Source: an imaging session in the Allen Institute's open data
# Inhibitory activity that builds while the picture stands still

A picture that does not move might be expected to fade from visual cortex. Among the inhibitory neurons of this mouse it grew clearer. Each new grating drew a burst lasting half a second, after which most of the cells fell below their previous level. They then climbed back selectively, under some gratings and not others. Six seconds after the screen had last changed, their activity identified the grating better than it had during the burst.

The mouse had not learned its task and hardly ran, and its stillness exposed a second surprise. Nearly all the inhibitory cells rose together whenever it fidgeted. But in the quiet second half of the hour, stirring to drink a drop of water split them: hundreds became more active, while a small group near the cortical surface was turned down for about half a minute.

## The circuit and the experiment

Inhibitory neurons in primary visual cortex come in several families. Other work has shown that parvalbumin (PV) cells inhibit the cell bodies of excitatory neurons, somatostatin (SST) cells inhibit their dendrites, and VIP cells mainly inhibit other inhibitory cells. Neurogliaform cells, common in layer 1, spread slow inhibition through the surrounding tissue. Between them, these families adjust the cortex to the image and to the animal's state.

In this six-month-old male, the calcium indicator jGCaMP8s was targeted to all inhibitory families at once, so no cell's family is known. A two-photon microscope followed a patch 400 µm wide at eight depths, from 45 to 320 µm, about 11 times a second for an hour. That spans layer 1 and roughly the whole of layer 2/3. The account covers 648 cell bodies, leaving out possible duplicates between depths and cells at the edge of the image. Activity is given as a percentage of baseline fluorescence, or in standard deviations (SD) of a cell's own fluctuations.

The mouse was at the first stage of a change-detection task (described by Garrett and colleagues, eLife, 2020). A stationary grating fills the screen and occasionally turns by 90°, with no blank in between. A prompt lick earns water. Here the grating changed 360 times and stayed for 6.8 to 36 seconds between changes, typically 8.6. It took four angles. The 0° and 180° gratings share one orientation, and the 90° and 270° gratings share the other. The members of a pair presumably differ in phase, meaning where the light and dark bars fall, and that word is used for the difference below.

The mouse earned water on only 8 of 326 changes, or 2.5%, about the 2% expected from its stray licking. The other 34 changes came with a free drop, mostly about 110 seconds apart, and it licked after every one, with a median delay of 0.36 seconds. It spent under 1% of the hour moving forward faster than 2 cm/s. These cells therefore belong to an animal that notices water but does not yet act on the screen. The visual results come from 317 changes that brought no water.

## What a still grating does

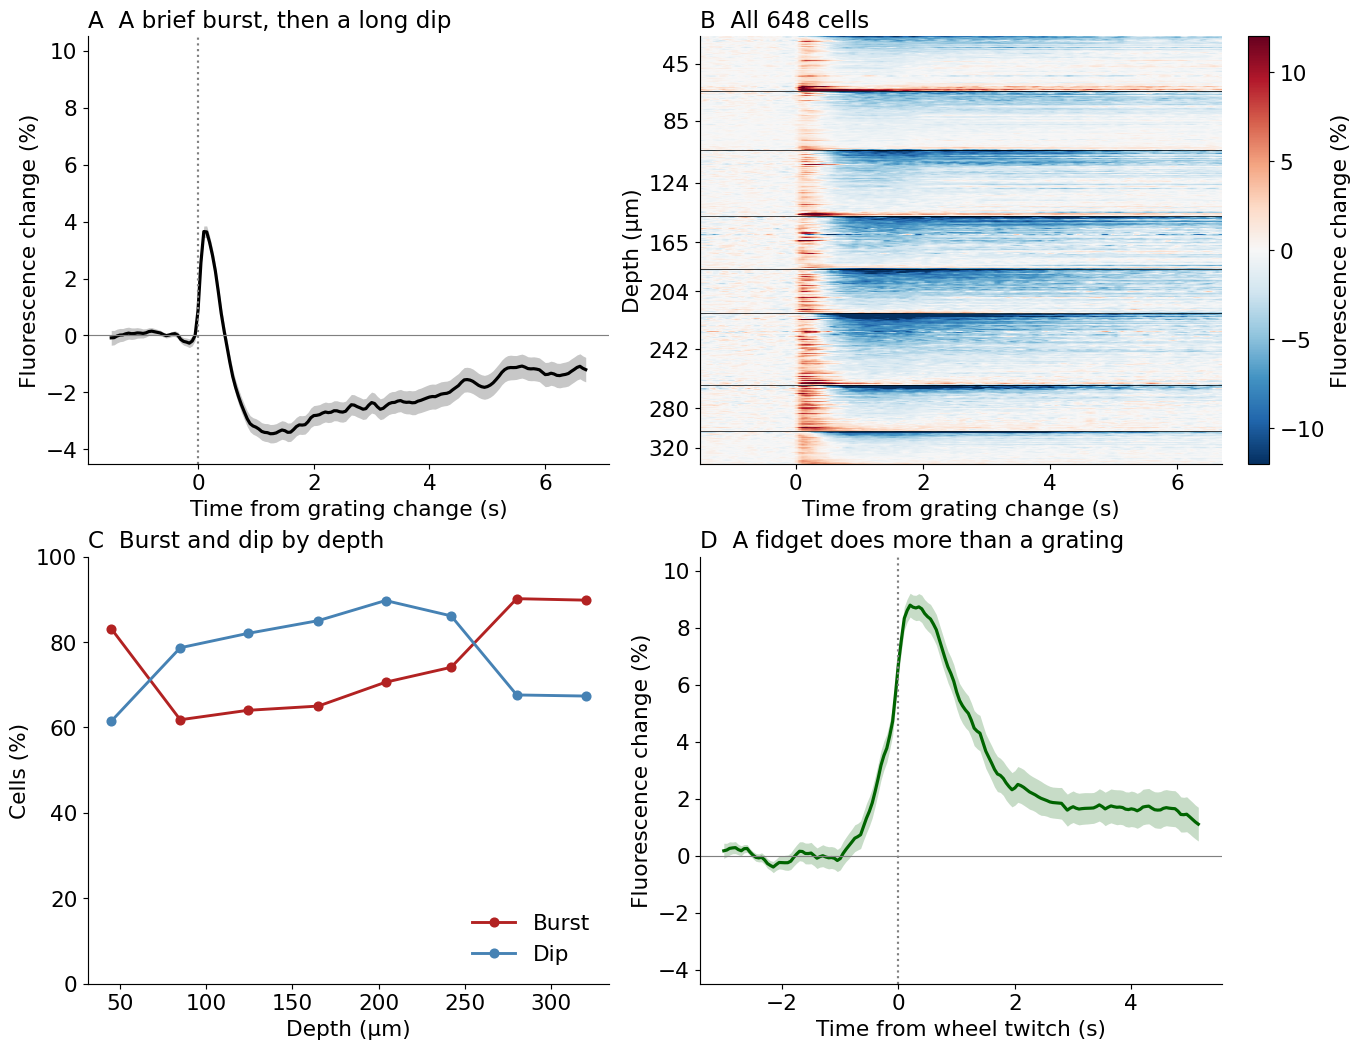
**1. A new grating lowers inhibitory activity for much longer than it raises it.** The population rose by 3.7%, peaking about 0.1 seconds after the change (panel A). By half a second it had fallen through its starting level. It reached 3.5% below that level at 1.3 seconds and took until 4.5 seconds to recover halfway. Over the first 6.7 seconds, the area of the dip was about twelve times that of the burst. The burst was significant in 73% of cells and the dip in 78%, and 53% showed both. Only 6% were raised during the dip.

The balance varied with depth (panels B and C). The burst was commonest at the top and bottom of the volume, in 83% of cells at 45 µm and 90% at 280 to 320 µm, against 62 to 65% at 85 to 165 µm. The dip was commonest in the middle, reaching 90% of cells at 204 µm, against 61% at the top.

Both were just as large on the 163 changes with no movement or licking, and both persisted through the hour. Some of the burst may be borrowed from the neuropil, the mesh of glowing fibres around each cell. Subtracting that glow in full, a harsh test, halved the burst, leaving it in 39% of cells and the dip in 61%.

The burst probably reflects the volley from the thalamus, whose fibres are known to reach layer 1 and the deep edge of the imaged volume. The dip could arise because a fresh image suppresses some inhibitory types. In other work, drifting gratings suppress VIP cells at high contrast (Millman and colleagues, eLife, 2020), as well as a smaller family called Sncg (Bugeon and colleagues, Nature, 2022). The cells that dipped most here tended to be those most active in the 20 seconds after the gratings ended (correlation 0.40). But the dip is too widespread to belong to one family, and it may also reflect a general loss of excitation from neighbouring cells.

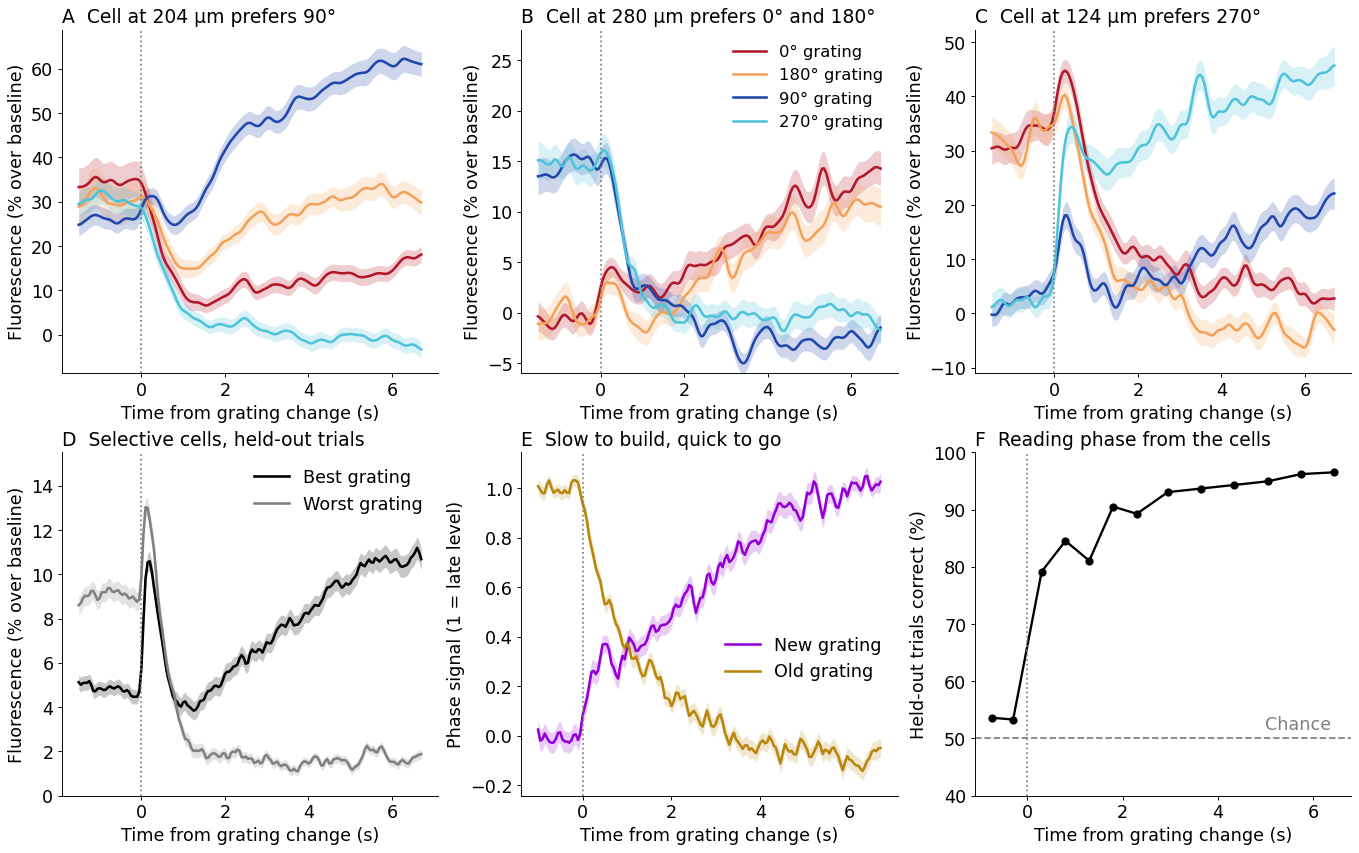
**2. The climb out of the dip is selective, so the grating becomes easier to read with time.** If the cells were merely forgetting the change, they would all drift back to a common resting state. Instead, selective cells recovered under their best grating and stayed low under their worst (panels A to D). On trials not used to choose those gratings, activity under the best one rose from about 4.5% at 1 to 2 seconds to 10.7% at 6 seconds. Under the worst it stayed near 2%. Much of the dip is thus the loss of activity that the previous grating had slowly built up.

Phase gives the cleanest measure of this growth. Orientation always alternated, so it could be guessed from the previous grating, whereas phase could not. In the first second, 71 cells (11%) distinguished the two phases. Around six seconds, 202 (31%) did. A readout of the whole population named the phase on 79% of held-out trials in the first half second and on 97% at six seconds, where chance is 50% (panel F). The late pattern was also more than an enlarged copy of the early one. Allowing for noise, the two correlated at only 0.41.

The growth survived on trials without movement (71% to 92%) and after full subtraction of the neuropil (74% to 96%). The neuropil alone improved little, from 79% to 83%.

The strongest rival is that calcium simply accumulates during steady firing. Simple accumulation would make the signal build and fade at the same pace. In fact the late pattern took about 2 seconds to reach half strength and only 0.7 seconds to fall by half once the grating changed (panel E). One result points the other way. Spike estimates derived from the fluorescence showed a doubling of phase-selective cells, from 42 to 87, but little improvement in the readout, which stayed near 79%. The information clearly lasts, but the indicator may exaggerate how much it grows.

Slowly rising responses have a precedent. Heintz and colleagues (Nature Communications, 2022) found that PV and VIP cells grow more responsive over seconds of a drifting grating, while most SST cells weaken. A plausible mechanism here is that inhibition from such weakening cells wears off and uncovers a steady, selective input. Small eye movements across the bar edges could keep that input alive, but eye position was not available to test this.

**3. Single cells have weak preferences, and mostly keep them.** At six seconds, 354 cells (55%) distinguished among the four gratings, with 40 to 62% doing so at every depth. In the typical selective cell, the grating explained only 5% of the variation between trials, and in just 16 cells did it explain more than 20%. Yet together the cells identified which of the four was present on 95% of trials.

Of 124 cells that were selective in the first half hour, 69% had the same best grating in the second, where chance is 25%. Between interleaved sets of trials the agreement was about 80%, so preferences shifted somewhat with time. A readout fitted to the first half still scored 95% in the second. Fixed wiring probably sets these preferences.

The larger change was in clarity. The second half hour had 392 selective cells, three times as many as the first, and 56% of them had favoured the same grating earlier. Differences between gratings grew by 38% while trial-to-trial scatter shrank by 15%. The mouse also became much stiller, moving the wheel during 18% of the first half and 5% of the second. That explains the smaller scatter but not the larger differences, which grew by 20 to 30% even on trials without movement. A slow change of state or growing familiarity with the gratings could be responsible.

## A twitch unites the cells and a drink divides them

**4. A twitch recruits almost the whole inhibitory population.** The mouse made 111 isolated fidgets away from water and licking, typically rocking the wheel through about half a centimetre. These raised 630 of the 648 cells and lowered one. The average rise peaked at 8.8%, more than twice the visual burst (first figure, panel D). Wheel movement predicted 42% of the variance in the population's average activity on held-out stretches, while the gratings predicted 2.5%. For the median single cell the shares were 9% and under 2%.

Shaking of the brain is an unlikely explanation. The rise began about half a second before the wheel moved, it had the same sign in nearly every cell, and 77% of cells kept it after full subtraction of the neuropil. The lead suggests that the cells receive a signal of arousal or motor preparation, although face movements too small to turn the wheel could come first. Acetylcholine is one candidate, since stimulating its source in the basal forebrain activates VIP and layer 1 cells in visual cortex (Alitto and Dan, Frontiers in Systems Neuroscience, 2013). Whatever the messenger, these cells need no running to be dominated by movement.

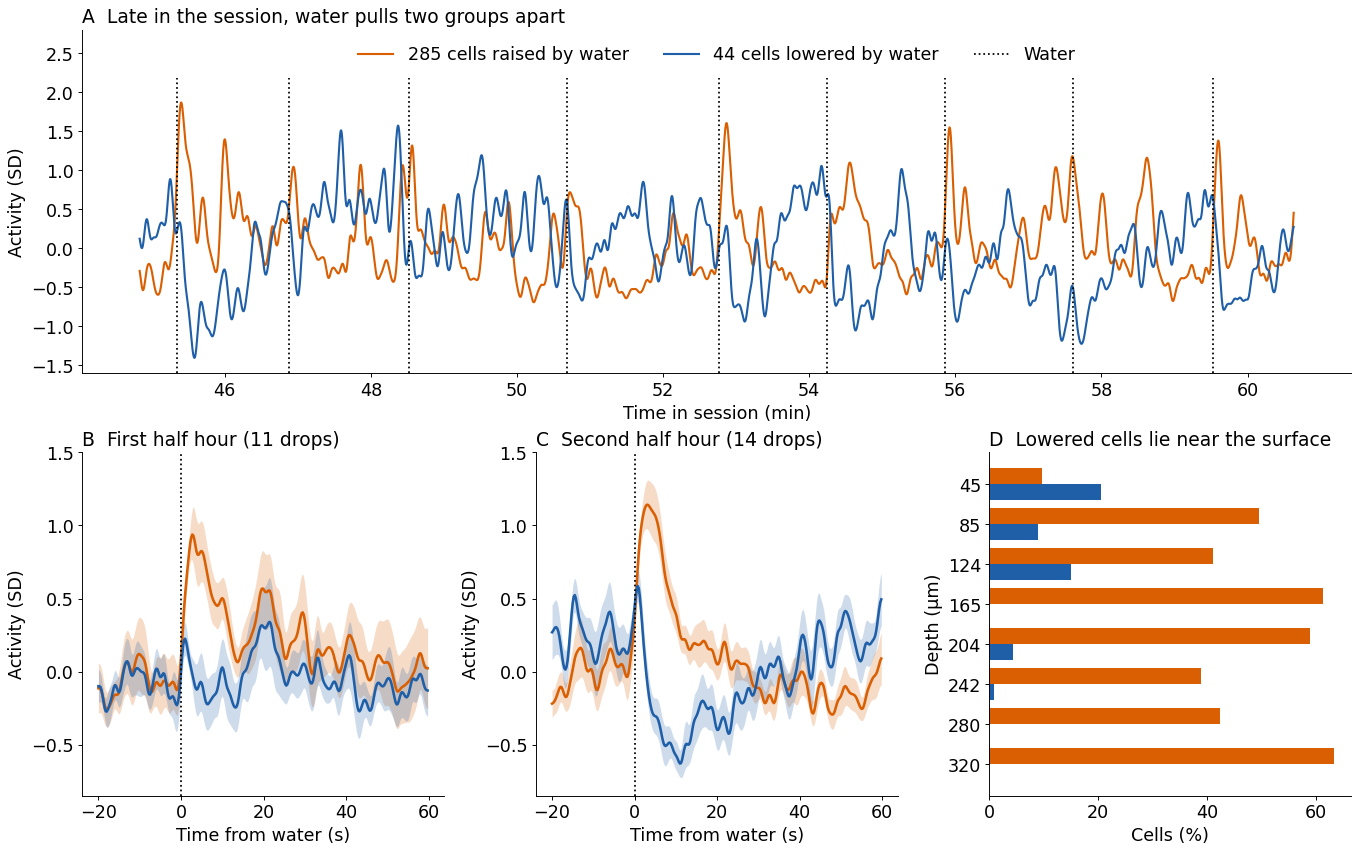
**5. Late in the hour, a superficial group is turned down after each drink.** Twenty-five free drops came at least a minute from any other. From 3 to 15 seconds after them, when most licking was over, 285 cells (44%) were more active than before and 44 cells (7%) were less active. The average response to the accompanying grating is excluded from these figures.

The raised cells were spread through layer 2/3, making up 39 to 63% of cells at each depth from 85 µm down, but only 10% at 45 µm. They rose by about 0.6 SD, equally early and late in the hour. VIP cells are known to respond to reward across the cortex (Szadai and colleagues, eLife, 2022) and are probably among them. However, the movements that accompanied drinking predicted two-thirds or more of this rise, so it is weak evidence for a reward signal as such.

The lowered cells were more distinctive. Forty of the 44 lay at 124 µm or above, where they made up 15% of cells, against 1% deeper down (panel D). At 45 µm they outnumbered the raised cells two to one. Their cell bodies were about a sixth larger in cross-section than those of raised cells at the same depth.

In the first half hour, water did almost nothing to them (panel B). In the second, they crept up between drops and fell after each one (panels A and C). They fell on all 14 late drops, by 0.67 SD on average, with the group chosen each time from the other drops. They were lowest at about 10 seconds, were still down at 15 to 30 seconds, and recovered thereafter. The neuropil around them barely changed, and slow drift of focus, under 5 µm, would not reset with each drop. Brief licks at a dry spout left them unchanged.

The fall may not need water. Fidgets briefly excited 42 of these 44 cells, but late in the hour left them about 0.2 SD lower a few seconds afterwards. Drinking brought about three times as much wheel movement as a typical fidget. Scaled up accordingly, the after-effect of late movements away from water predicted about four-fifths of the fall, with a similar time course. That is an extrapolation, since even the largest spontaneous movements produced much smaller falls than a drink. Away from water, the two groups' slow fluctuations correlated at +0.55 early, when movement drove both, and at −0.25 late (+0.13 for groups chosen from early drops alone).

One reading is that these cells are most active in a drowsy state, which the mouse entered only later and from which each drink roused it. Bugeon and colleagues found that some neurogliaform cells, and a putative layer 1 type of VIP cell, fire most in resting, synchronised cortex. They linked such preferences to receptors through which acetylcholine inhibits a cell. Depth and size make neurogliaform cells a reasonable guess here. Without pupil size or cell identities it remains a guess. The contrast between early and late was not predicted, and the fall tracked time in the session better than stillness before each drop.

## Neighbours and loners

**6. Shared activity spans the whole patch, with only a faint local structure.** With average visual responses set aside, 97% of cell pairs were positively correlated over a second or two. At the same depth, cells 15 to 50 µm apart correlated at 0.37, and cells more than 300 µm apart still correlated at 0.33. Full subtraction of the neuropil lowered these to 0.23 and 0.18 but kept the shallow slope.

Removing the fluctuation common to all cells sets the average pair to zero. Close neighbours then correlated at 0.07 and distant ones at 0.02. This local part faded faster with depth than sideways. It was down to zero between cells 120 µm apart vertically, yet was still 0.04 at 100 to 200 µm within a plane. The 44 cells lowered after drinking stood out against this background, correlating with one another at 0.29 on the same measure.

Grating preferences were almost fully intermingled. Close neighbours shared a best grating 29% of the time and distant cells 25%, although neighbours' tuning was reliably a little more alike. This pattern would be expected if a broadcast state signal reached every cell, while weaker inputs were shared by layer, cell type and position in the visual map.

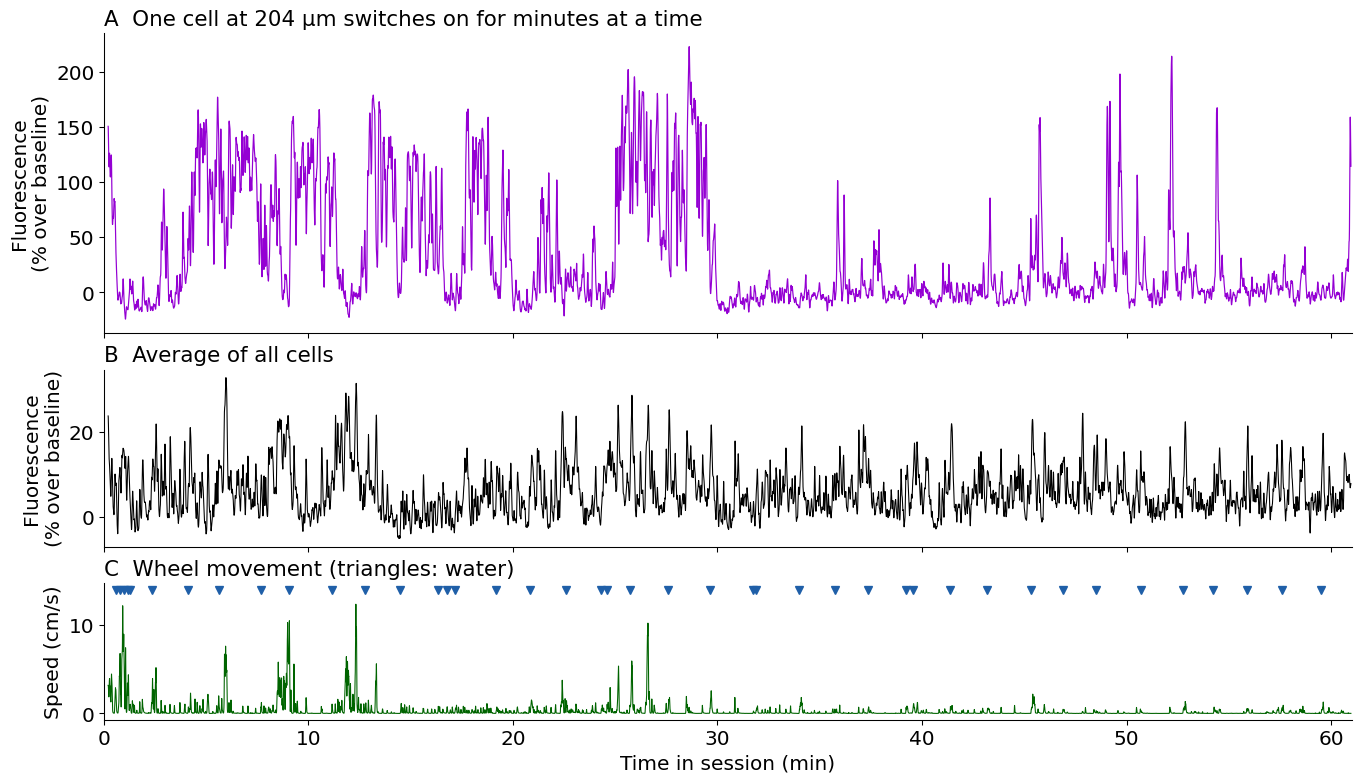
**7. A few cells break the rules.** The median cell followed the population average with a correlation of 0.57. One cell at 204 µm scored 0.04. It switched into flickering plateaus that roughly doubled its fluorescence. Ignoring brief gaps, seven lasted a minute or more and the longest about three and a half minutes. It was on for 52% of the first half hour and 5% of the second. It had no clear grating preference and no overall correlation with wheel speed. It had not died or left focus, because its resting brightness was unchanged and its brief late episodes reached the same peak as the early ones. It may follow a slow neuromodulator, or be able to sustain its own firing. One cell cannot distinguish these.

Three other cells were exceptionally selective, with the grating explaining 50 to 58% of their variation between trials, ten times the typical share. The strongest (second figure, panel A) climbed to 61% above baseline under the 90° grating and sat at baseline under the 270° grating, which has the same orientation. It was about as active in the 20 seconds after the gratings ended as under its favourite. Its selectivity may therefore come from being suppressed by the wrong pattern of light and dark, and gradually released under the right one.

## What this adds up to

In this one untrained mouse, the same inhibitory cells carried a half-second notice that the image had changed, a description of the image that built over seconds, and a state signal that could last tens of seconds. Movement dominated their overall level, while the grating was held in many small differences between cells.

If the slow build-up reflects firing, it could serve change detection. Inhibition matched to the current image would increasingly damp the response to whatever has been there for a while, and its collapse after a change would give the new image a few seconds of freer passage. That is a hypothesis, since excitatory cells were not recorded. What the session does show is that these cells kept describing the grating on the screen while the mouse's licking made no detectable use of it.

